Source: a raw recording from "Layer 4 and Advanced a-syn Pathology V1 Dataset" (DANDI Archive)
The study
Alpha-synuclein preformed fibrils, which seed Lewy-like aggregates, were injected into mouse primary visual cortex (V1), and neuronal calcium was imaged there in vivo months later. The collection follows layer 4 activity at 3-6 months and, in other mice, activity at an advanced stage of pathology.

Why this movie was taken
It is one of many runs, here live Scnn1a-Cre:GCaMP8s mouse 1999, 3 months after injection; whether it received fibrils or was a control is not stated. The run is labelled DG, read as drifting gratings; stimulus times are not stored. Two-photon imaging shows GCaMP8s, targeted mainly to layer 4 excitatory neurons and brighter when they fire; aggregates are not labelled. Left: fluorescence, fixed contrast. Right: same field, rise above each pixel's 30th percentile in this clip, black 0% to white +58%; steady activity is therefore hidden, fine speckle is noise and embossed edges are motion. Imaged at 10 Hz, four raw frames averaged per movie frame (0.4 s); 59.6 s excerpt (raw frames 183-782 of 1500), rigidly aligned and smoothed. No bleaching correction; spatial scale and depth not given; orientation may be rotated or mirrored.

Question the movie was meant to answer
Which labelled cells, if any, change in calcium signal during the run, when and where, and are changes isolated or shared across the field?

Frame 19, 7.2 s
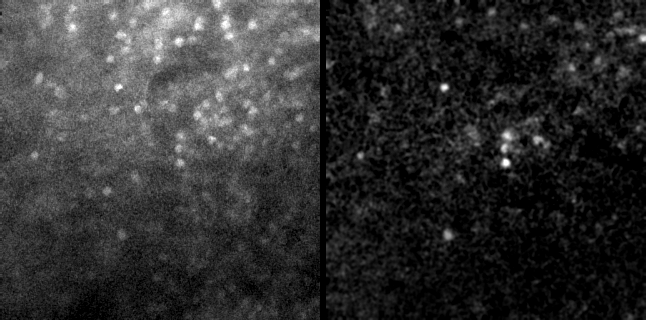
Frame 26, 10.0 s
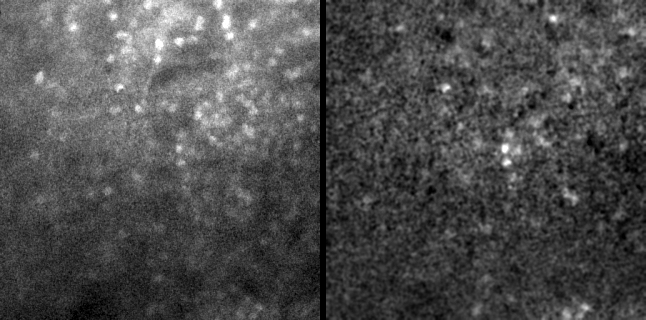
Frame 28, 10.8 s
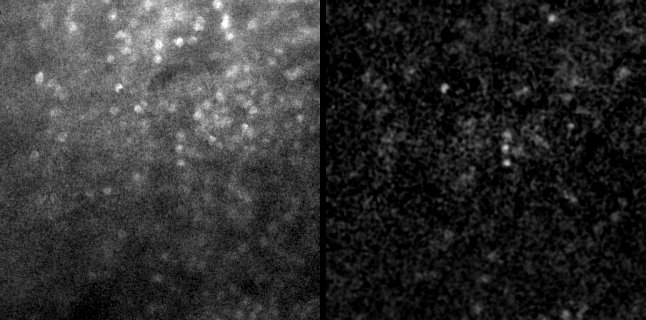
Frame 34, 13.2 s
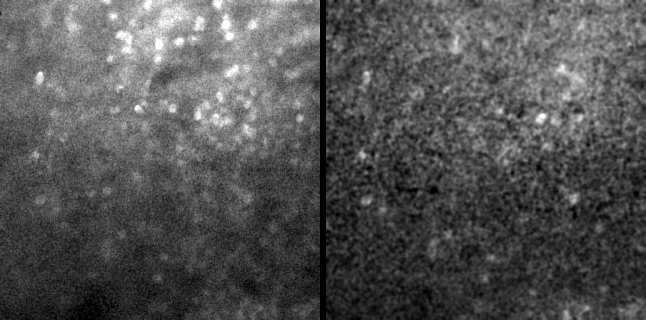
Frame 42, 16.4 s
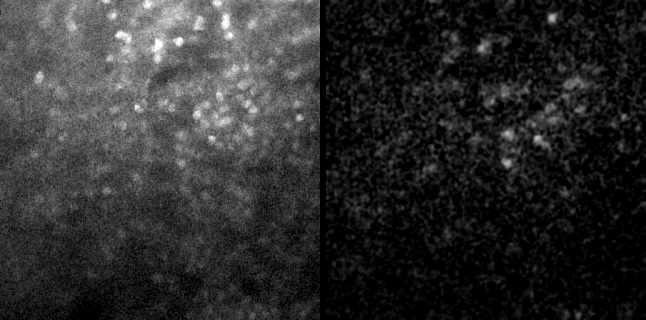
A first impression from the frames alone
A neuron goes from a dark hole to the most persistent responder of the minute. Seen: the rise panel has a soma-sized dark hole at 1.6, 3.2, 4.8, 7.2 and 18.4 s, at the place where the lower-right neuron later shines (28.8-47.6 s and again to 59.6 s). The cell was therefore below its own 30th percentile while its surroundings were above theirs. The notes describe its firing but not this earlier deficit. Inference: it moved from a low-calcium state to sustained or repeated firing, through a stimulus change, spontaneous up-regulation or loss of inhibition. Slow depth drift bringing the soma into focus is a serious alternative. Baseline shifts in single cells matter in a synuclein study, but nothing here links this one to pathology.

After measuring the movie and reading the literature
Neuron's early dark hole is mostly display artefact
One neuron in mouse visual cortex glowed for the second half of the minute, and it looks like a dark hole earlier mostly because that later glow raised the baseline used for the display, not because it had been suppressed.

What cannot be tested comes first: there are no stimulus times, depth stack, behaviour record or frames beyond the 60 s excerpt, so why this neuron became active is unknown. The claims below concern one cell of 315.

The late activity is real. The soma's neuropil-corrected signal is flat for about 25 s, climbs from 25.6 s and stays above rest from 28.0 s to the end, rising and falling over seconds without returning fully to rest. It is the only one of 315 candidate somata active for half the clip. Focus drift is unlikely: the spot keeps its place and width, 14 low-variance somata within 60 px change by ratios of 0.75-1.55 against 4.14 for this cell, and residual shifts are at most 0.3 px.

The early hole is mostly made by the display. Each pixel is compared with its 30th percentile over this excerpt. A cell active for half of it has that level pushed up into its resting range, while the neuropil was brightest at the start and then dimmed, so the surround looks raised and the cell dark. The choice of excerpt therefore produces the effect; four-frame averaging is not needed to explain it. In raw fluorescence the soma is always brighter than its surround, and in four of the five quoted frames it is mid-range for its quiet period; in the fifth both soma and surround are low. An early-only baseline cuts the hole from -14.6 to -3.4 points, and adding later frames brings it back stepwise. Subtracting the late activity leaves -1.7. Implanting it in 17 silent somata turns -2.1 into -15.5, with an implant about 18% too strong.

Several measurements do not favour this reading. A residual of -3.4 to -4.1 remains, deeper than the median soma's -0.7, though 17% of somata are deeper. Contrast in the first 8 s is slightly lower (25.6 vs 30.1). Nine of the ten deepest holes in the field stay deeper than -6 with the early-only baseline, so dark spots elsewhere often mark cells that truly brightened later. The relation between hole and later step is strong here (-0.78) but weak among rising cells in the other four movies (-0.20 to -0.24).

Long activity occurs in all four other movies, but the switch-on pattern was found in only 1 of 1323 somata there, in another mouse's spontaneous run. A grating is thus not required for such an epoch, nor excluded here. Nothing links it to synuclein: injection is unknown and aggregates are unlabelled. No paper for this dataset was found. The nearest opened one, PMC8032960, already shows that baseline choice changes calcium readings; only this instance is new.

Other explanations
1. True early low-calcium or inhibited state (about 6%). For: residual -3.4 to -4.1; contrast 25.6 vs 30.1 in the first 8 s; other cells in the field show real early lows. Against: raw level mid-range in four of five quoted frames; 11% of all somata and 9% of 186 brightness-matched ones differ as much or more.
2. Depth drift into focus (about 4% for the step). For: high-pass contrast over mean rises from 0.069 to 0.074, with no reference stack. Against: 17 silent somata hold contrast 0.98-1.02 over six windows; 14 low-variance somata within 60 px fall slightly (1.03 to 0.96), with late/early ratios 0.75-1.55 against 4.14 for the target; width is 2.3-2.6 px while amplitude triples; residual shift is at most 0.3 px.
3. Grating-driven epoch (about 50% as cause, untested). For: DG run; a late autocorrelation peak of 0.50 near 10.8 s. Against: about three cycles, a weak population peak (0.15), no stimulus times; a similar epoch in a spontaneous run.
4. State change or spontaneous firing (most of the remainder, untested): no behaviour record.
5. Pathology-related hyperactivity (under 5%): injection unknown, aggregates unlabelled, one cell.

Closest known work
PMC8032960 (opened, passages) is nearest: F0 method strongly changes the reading of calcium traces, with some negative amplitudes that the authors say could come from declining fluorescence. Same: baseline choice and falling field can make false deficits. Differs: other F0 methods and tissue; not a hole at a late-active soma. Left as new: only this instance.
PMC8643497 (opened, passages): layer 2/3 S1, nine months after striatal fibrils, raised activity; corrects for neuropil and uses a sliding 8th percentile. Differs in area, layer, time and group comparison; no switch-on cell in the passages read.
PMC11785254 (opened, passages): reports cortical hyperexcitability after fibrils and cites calcium imaging of it; no such single-cell onset in the passages read.
PMC6971207 (opening only): layer 4 V1 longitudinal imaging with gratings; different question.
PMC5030095 (opening only): behavioural-state effects in V1 layers 2/3 and 4; a candidate cause, untested here.

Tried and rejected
Depth drift, by silent-soma contrast, nearby somata, spot width, sharpness and shift: too small. Early suppression, by raw levels, baseline window, subtraction and implantation: mostly rejected, small residual kept. My earlier use of (248,103) and (147,82) as further examples of the artefact is withdrawn: their holes stay at -11.4 and -6.8 with the early-only baseline. Field-wide hole-versus-step correlation: holds without the target (-0.82) and without early-changing cells (-0.69), but weak in the other movies for rising cells. Stimulus rhythm: undecided. Saturation: 3 pixel-frames. Only the 60 s excerpt was available.

